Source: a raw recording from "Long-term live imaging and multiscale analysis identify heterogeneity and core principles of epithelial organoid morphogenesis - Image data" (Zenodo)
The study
The authors grew patient-derived human cholangiocarcinoma organoids and adult mouse pancreas organoids from cell clusters in matrix gel inside FEP-foil cuvettes, and imaged many in parallel by light-sheet microscopy every 30 min for up to seven days, with temperature and CO2 control. The aim was to quantify organoid behaviour from single cells to whole cultures.

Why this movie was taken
It is one of many recordings of untreated cultures; no treatments were compared. It shows mouse pancreas organoid culture (Rosa26-nTnG), with nuclear tdTomato in grey; cell outlines and lumen are unlabelled. Zeiss Lightsheet Z.1, 20x/1.0; one panel, about 1.02 µm per pixel (from the paper). There are 48 frames 30 min apart, 0 to 23.5 h relative to the first frame, within about days 4-6 of culture (exact start unknown). Medium was exchanged about every 48 h, at unknown times. The authors cropped the region and time window from a larger recording. Each frame is a maximum-intensity z-projection, so near and far walls and neighbouring objects overlap and depth is lost. Contrast is fixed (gamma 0.8); drift is not corrected.

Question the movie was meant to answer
What, if anything, changes in the organoid's size, shape, position and nuclei over about a day?

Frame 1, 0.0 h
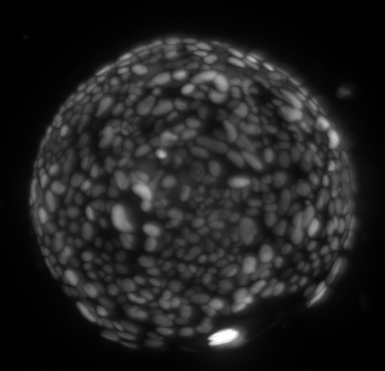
This is a mouse pancreas organoid, a closed cyst of duct-like epithelial cells grown in matrix gel. In such cultures the cells typically form a polarised monolayer, apical side inward. They move ions, and water follows, into the lumen, so pressure stretches the wall while division adds cells. Known outcomes are steady swelling, or leakage and collapse followed by resealing. Without Cre, nTnG cells carry tdTomato in their nuclei, so the label reports where cells sit and how their nuclei are shaped, but not junctions or lumen. The recording asks how this untreated cyst balances growth, pressure and cell turnover over a day.

Now the organoid is large and probably inflated: hundreds of nuclei trace a nearly round outline, and those at the rim lie flat along it, as expected of a thin, stretched epithelium. Nuclear size and brightness vary, partly because near and far walls overlap; I see no unambiguous mitosis. The lower flank is the exception: nuclei stop short of the circular contour, leaving a gap crossed by a faint line. That wall may be very thin, indented or locally damaged. An extremely bright, striped body lies there, possibly a dying cell or debris; its stripes may mean it shifted between z-planes.

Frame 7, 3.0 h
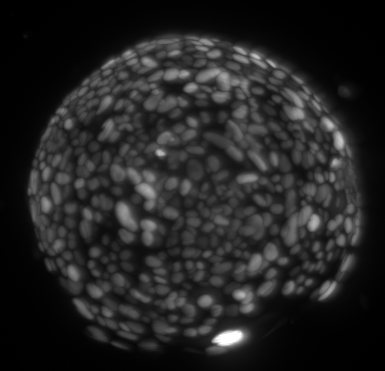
The organoid is still swelling as a closed, pressurised cyst: it stays round while its diameter grows by roughly 2% in 3 h, gradually rather than in a jump. Continued fluid secretion into the lumen could drive this, with the wall stretching as it fills. The wall also seems to gain a cell: in the upper-left wall a nucleus seen at 0.5 h gives way to a faint disc at 1.0-1.5 h, and two small nuclei occupy its place by 2.0 h. That fits a mitosis, with tdTomato dispersing when the nuclear envelope breaks down and re-entering the daughter nuclei, although overlapping layers could hide the true parentage. Most nuclei keep recognisable neighbours but shift by a fraction to about one nuclear length, some in opposite directions, such as a rounded nucleus near the lower flank. Probably cells creep within the sheet, or near and far walls slide past each other in projection.

The nucleus-poor lower flank neither closes nor spreads greatly, and the organoid does not deflate, so an open breach there is unlikely; a thin, stretched or poorly labelled wall fits better. The very bright body stays intact and moves only slightly, while a dimmer nucleus emerges beneath it. That persistence makes rapid fragmentation or freely drifting debris less likely, but its identity remains open.

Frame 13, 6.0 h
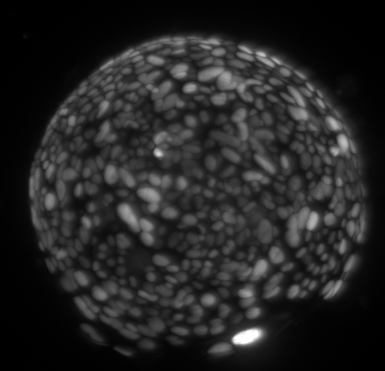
The epithelium keeps rearranging while the cyst swells more slowly: its width grows by only about 1% and the round outline holds, so the lumen probably stays sealed. Motion is clearest at the nucleus-poor flank. The very bright body glides steadily along the wall by roughly two-thirds of its length, leaving behind the dimmer nucleus it had overlapped. With its stripes mostly gone, it is a smooth ellipse lying along the surface, so an intact, strongly labelled nucleus now seems likelier than the debris or dying cell I first suggested. It may belong to a wall cell or to one crawling on the outside. Nearby, overlapping nuclei separate and one shifts toward the gap, as if cells were spreading into it, though the gap remains.

The wall also adds cells. In the lower-left wall a round nucleus seen at 5.0 h turns into a faint disc at 5.5 h, and by 6.0 h two small nuclei sit side by side in it: nuclear tdTomato probably dispersed at mitosis and was reimported by two daughters. Close by, a larger disc about 30 µm wide appears by 5.5 h where two pale nuclei had been, and persists. It is probably another cell in mitosis, though without visible daughters local thinning of the wall remains possible.

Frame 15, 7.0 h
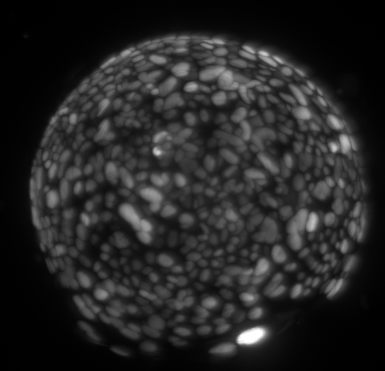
The epithelium is adding cells as well as stretching: two of its faint discs now look like divisions that have run to completion. The disc in the lower-left wall breaks up by 6.5 h, and by 7.0 h small, dim nuclei occupy its place. This fits daughter nuclei re-forming their envelopes and reimporting tdTomato, and about an hour from dispersal to new nuclei is a plausible mitotic timescale. A similar disc, present at 6.0 h beside a large, pale nucleus right of centre, is also replaced by compact nuclei. These changes favour mitosis over the wall thinning I had considered, although overlapping layers could hide the true parentage. Another faint disc appears farther right at 6.5 h and persists, possibly the next cell entering division.

The cyst barely changes in width, so these divisions do not visibly enlarge it within the hour. At the nucleus-poor flank, the bright nucleus shifts slightly farther, but nearby nuclei move the same way, suggesting partly shared wall movement. The gap remains.

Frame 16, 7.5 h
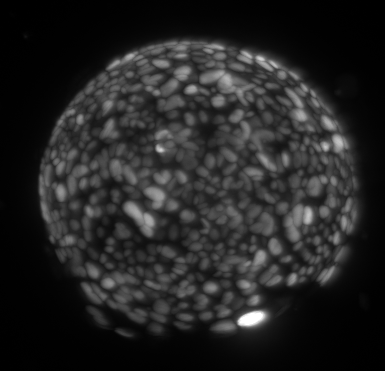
The cyst abruptly loses volume: after hours of slow swelling, its diameter falls by about 5% across and 8% from top to bottom within 30 min. If depth shrinks similarly, that is roughly 15-20% of its volume, far more than cell turnover could remove so quickly. Lumen fluid most likely escaped through a brief opening, letting the stretched wall recoil elastically, perhaps with actomyosin contraction; in other pancreas organoids, loosening the tight junctions is enough to shrink the lumen (PMC12807866). A medium exchange that drew water out osmotically is an alternative, since its timing is unknown.

The epithelium stays coherent: the outline remains rounded, and recognisable nuclei draw closer together while keeping their neighbours. The wall draws in on every side, but the lower flank moves inward most, carrying the very bright nucleus and its dimmer neighbour together. Debris in the surrounding gel stays still, so this asymmetry belongs to the organoid and is not stage drift. The nucleus-poor patch there is a plausible weak point, but it does not visibly widen, and no expelled cells mark a leak. My inference that the lumen stayed sealed may therefore hold only up to 7.0 h.

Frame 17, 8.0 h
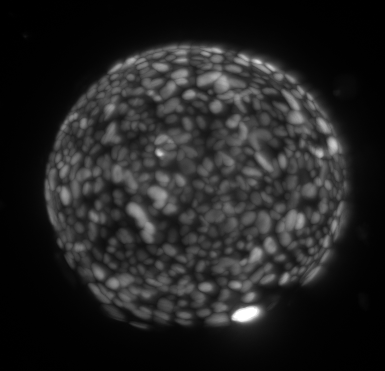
The cyst is still losing fluid: it shrinks by about another 5% across and 3% from top to bottom, making the collapse a process of at least half an hour and up to an hour rather than a single snap. If depth follows, a little over a quarter of its 7.0 h volume is gone. The wall again draws in from all sides, as expected when a common pressure falls.

The outline stays smooth and convex, without folds, so the epithelium is probably still under tension and shortening as the lumen drains. A large tear should empty faster; a small leak, perhaps aided by actomyosin contraction, fits better, and osmotic water loss after a medium exchange remains possible. Flat nuclei at the lower-right rim crowd together, while most recognisable neighbours stay together. The nucleus-poor patch narrows, and the bright nucleus and rim nuclei flanking it approach each other. That shows no widening hole there, and suggests a stretched, compliant piece of wall recoiling, though a small pore would be invisible with this label.

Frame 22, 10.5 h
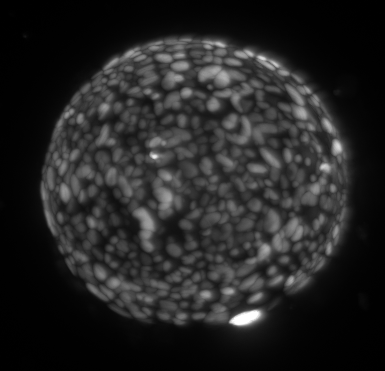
The cyst has stopped draining and is refilling, so its wall has probably resealed and secretion into the lumen again outpaces leakage. There is no further contraction after 8.0 h. Instead the diameter climbs gradually, by about 2-3% over 2.5 h, or roughly 5-6% in volume if depth follows. That resembles the swelling rate before the collapse, suggesting that ion and water transport survived it, and most of the lost volume is still missing. Recovery from osmotic shrinkage could look similar.

The outline expands mainly upward and to the left, while the lower-left rim draws inward and flattens slightly. Debris in the gel does not move, so the organoid is truly reshaping as it swells. At the nucleus-poor flank, the very bright nucleus lengthens and tapers along the wall and its neighbour also becomes more elongated, as expected if this piece is being stretched again. Near the central chain of bright nuclei, a dark gap widens, through cell rearrangement or layers sliding in projection. Beside a compact bright body near the right rim, a faint disc ringed by tiny round nuclei appears at 9.5 h and persists to 10.5 h. It is probably a cell in mitosis, as no daughters are visible yet; the tiny bodies could instead be fragments of dying cells.

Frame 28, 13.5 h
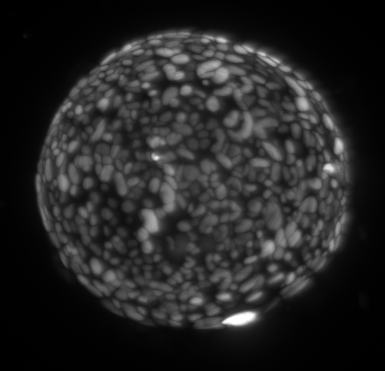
The resealed cyst keeps refilling: its diameter grows by about 2% in both directions, or some 6% in volume if depth follows. The gain is gradual, with no second leak, so fluid secretion probably outpaces leakage, while division may add wall. It is still below its pre-collapse size.

The lower rim, flattened earlier, bulges slightly outward again as expected when pressure returns. There the very bright nucleus slides along the wall and draws out a finer tip; its dim neighbour becomes a long, flat nucleus. Beyond them, a faint spindle spans the nucleus-poor patch, perhaps a flattened, weakly labelled nucleus, so the wall there may be covered by a very thin cell.

Below the central chain, a nucleus recognisable through 13.0 h gives way to a large faint disc at 13.5 h, beside another seen since 13.0 h. Both probably mark cells entering mitosis, but no daughters are visible yet. The chain itself kinks and closes up, through rearrangement or overlapping layers sliding.

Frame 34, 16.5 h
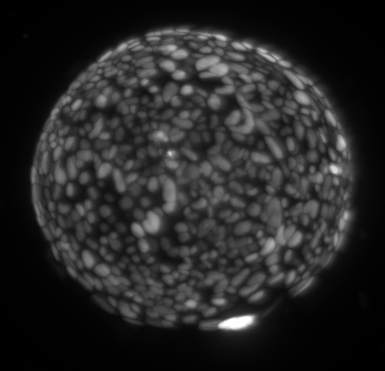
The organoid is still refilling without another leak: it grows by nearly 3% across and about 2% from top to bottom. That is a gain of perhaps 5-6% in volume, if depth follows the average. By these estimates it remains some 14% below its pre-collapse volume, so secretion takes far longer to restore the lumen than the leak took to empty it.

The discs below the central chain support the mitosis reading. The larger one persists at 14.0 h, breaks up by 14.5 h, and by 15.0 h two small nuclei lie in its place; the one beside it gives way to a small nucleus by 14.5 h. The two nuclei are probably daughters, although overlapping layers obscure parentage. In the upper chain, a compact bright body that had changed little for hours stretches, splits into specks around 15.5 h and leaves a smaller remnant, perhaps a dying nucleus fragmenting.

At the nucleus-poor patch, the bright nucleus lengthens by nearly a tenth and overlaps its flat neighbour more, while the faint strand beyond persists and looks more drawn out. The wall there is probably stretching again but remains intact.

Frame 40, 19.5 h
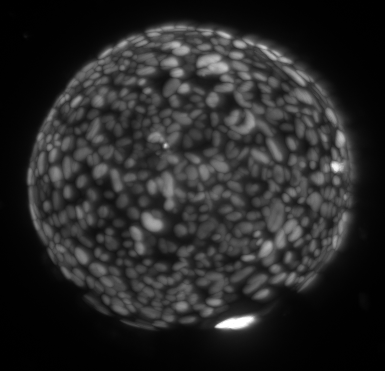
The cyst is still refilling without another leak. It gains about 1.5% in width and 1% in height over 3 h, or some 4% in volume if depth follows, and by these estimates remains about 2% short of its pre-collapse size in both directions.

The weak lower flank takes up part of this stretch. Rim nuclei on either side of the very bright nucleus move apart, widening the nucleus-poor stretch, while that nucleus lengthens and sharpens to a point. Its flat, dim neighbour shortens progressively from its far end and is almost lost to view by 18.0 h. It probably slid behind the bright nucleus, though thinning or loss of label is possible.

The wall keeps adding cells: right of centre, a nucleus seen at 17.5 h becomes a faint disc at 18.0 h, two dim spots show in it at 18.5 h, and small nuclei stand apart in its place by 19.0 h, probably the daughters of a division. Higher in the wall, a hooked profile keeps its shape around a dark space and a rounded neighbour. It formed between 8 and 10.5 h, when an upright nucleus met a dimmer one lying across its end, so it may be two overlapping nuclei. The fragment from the suspected dying cell persists as a small speck, so clearance is slow. A bright body near the right rim becomes lobed, possibly another dying nucleus.

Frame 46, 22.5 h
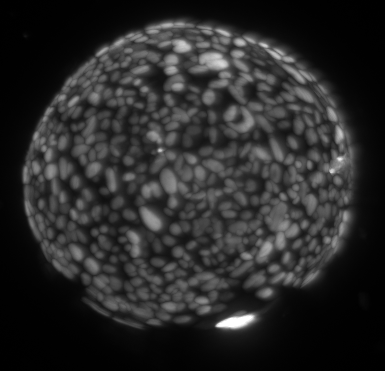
The cyst keeps refilling without another leak, gaining about 1% in both width and height. By these estimates it is still 1-2% short of its pre-collapse diameter. The lower flank still yields: nuclei bordering the nucleus-poor patch move farther apart, and the lower-left outline steps inward more clearly by 22.5 h. That step could be a local indentation or another stretch of sparse, thin wall.

The very bright nucleus barely changes, but a dim one now peeks out behind it. This is probably its flat neighbour, supporting sliding over loss of label.

Cell turnover continues. The lobed body near the right rim stays compact through 21.0 h, then breaks into specks by 21.5 h, strengthening the case for a dying nucleus. Left of the central chain, a nucleus present at 19.5 h gives way to a faint disc at 20.0-20.5 h; two dim spots appear in it at 21.0 h, and two small nuclei stand there from 21.5 h. That sequence, about an hour and a half from dispersal to new nuclei, is probably a completed division. The crescent profile persists, so whatever holds it in shape is not a brief squeeze.

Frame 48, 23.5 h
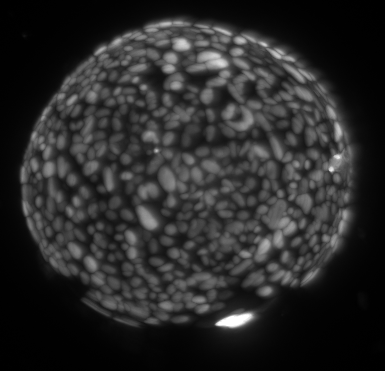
The cyst is in a quiet phase of refilling and ends the recording inflated and closed. It widens by only about 0.5% in the last hour and its height hardly changes, close to the measurement limit, with no second leak. Most recognisable nuclei keep their neighbours. Those toward the left shift leftward by more than those on the right; debris in the gel stays still, so this fits slight widening plus a small shift or turn of the organoid itself.

The weak lower flank also holds: the very bright nucleus shortens slightly but stays in place with the dim one behind it and the faint strand, and the lower-left step does not deepen. The crescent profile and the fragments of both suspected dying cells persist, so clearance takes hours. I see no clear new division.

Over the day, a little over a quarter of the volume was probably lost within an hour, and about three-quarters of that loss was regained over the next 15.5 h. That asymmetry fits a leak, resealing and slow secretion, though osmotic shrinkage is not excluded and nuclei cannot show the leak site.

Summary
The organoid behaves as a fluid-filled epithelial cyst: secretion probably inflates the lumen, the wall holds the pressure, and division and death renew the wall. From 0 to 7.0 h the cyst swelled by about 3-4% in diameter. Between 7.0 and 8.0 h it shrank by roughly 10% in diameter, a little over a quarter of its volume if depth followed, while staying smooth and rounded. A small leak with recoil of the stretched wall is my preferred explanation; in other pancreas organoids, disrupting the epithelial barrier is enough to shrink the lumen (PMC12807866). From 8.0 h to the end it enlarged gradually, as expected after resealing, and recovered about three-quarters of the loss.

Nuclei that fade to discs and are replaced by small nuclei suggest divisions throughout the day, near 0.5-2 h, 5-7 h (at least three), 13-15 h, 17.5-19 h and 19.5-21.5 h. Two nuclei probably fragmented, near 15.5 h and 21.5 h, and their remains persisted. Throughout, one nucleus-poor flank stayed bridged by only a few flat nuclei and a faint strand.

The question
The movie answers this partly. Size clearly changes: swelling (0-7.0 h), collapse (7.0-8.0 h), slow recovery (8.0-23.5 h), ending close to the starting size and about 7% below the 7.0 h volume. Shape stays rounded and about 4-6% wider than tall throughout, but the lower rim flattens by 10.5 h and the outline is stepped at 23.5 h. Position changes too: debris in the gel stays still, yet the organoid's centre shifts away from the nucleus-poor flank by about 6% of its diameter, less than half of it with the collapse and the rest as refilling pushes the opposite wall out. That is uneven shrinkage and swelling rather than stage drift, and nothing shows active migration. Nuclei crowd, spread and change neighbours locally, with probable division and death, but overlapping layers prevent reliable counts or lineages. The cause of the collapse is unresolved, because the lumen and junctions are unlabelled and medium-exchange times are unknown.

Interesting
1. The cyst loses over a quarter of its volume in about an hour and has not fully refilled 15.5 h later. This could mean a pressure-triggered leak that reseals; the size change is certain, the leak moderately likely. Another untreated organoid in the dataset also shrinks by about 10% within 1.5 h and then re-expands, while its neighbour in the same field does not visibly shrink, which suggests that such events can be private to one organoid rather than a response to the medium. Fluorescent dextran in the medium or lumen, a membrane label and logged medium exchanges would separate leakage from osmotic shrinkage. Blocking CFTR-dependent secretion should slow refilling.

2. The nucleus-poor flank persists beside an exceptionally bright nucleus, which is rounded-oval at 7.0 h and lengthens by about 40% to a taper by 21 h as the cyst refills. It may be a thin, compliant patch whose nuclei deform under tension, or the bright nucleus may belong to a different cell outside the wall. I have low confidence in either. Full z-stacks, E-cadherin and vimentin staining, DNA-content measurement and laser ablation would test this.

3. A hooked nuclear profile forms in the upper wall between 8 and 10.5 h and is almost ring-shaped at 23.5 h. It arises where an upright nucleus meets a dimmer one lying across its end, next to a rounded nucleus, so two overlapping nuclei are a simple explanation; one nucleus bent around a vacuole or an engulfed cell is also possible. The shape's persistence is clear, its cause speculative. Single z-slices with membrane and lysosome labels would decide.

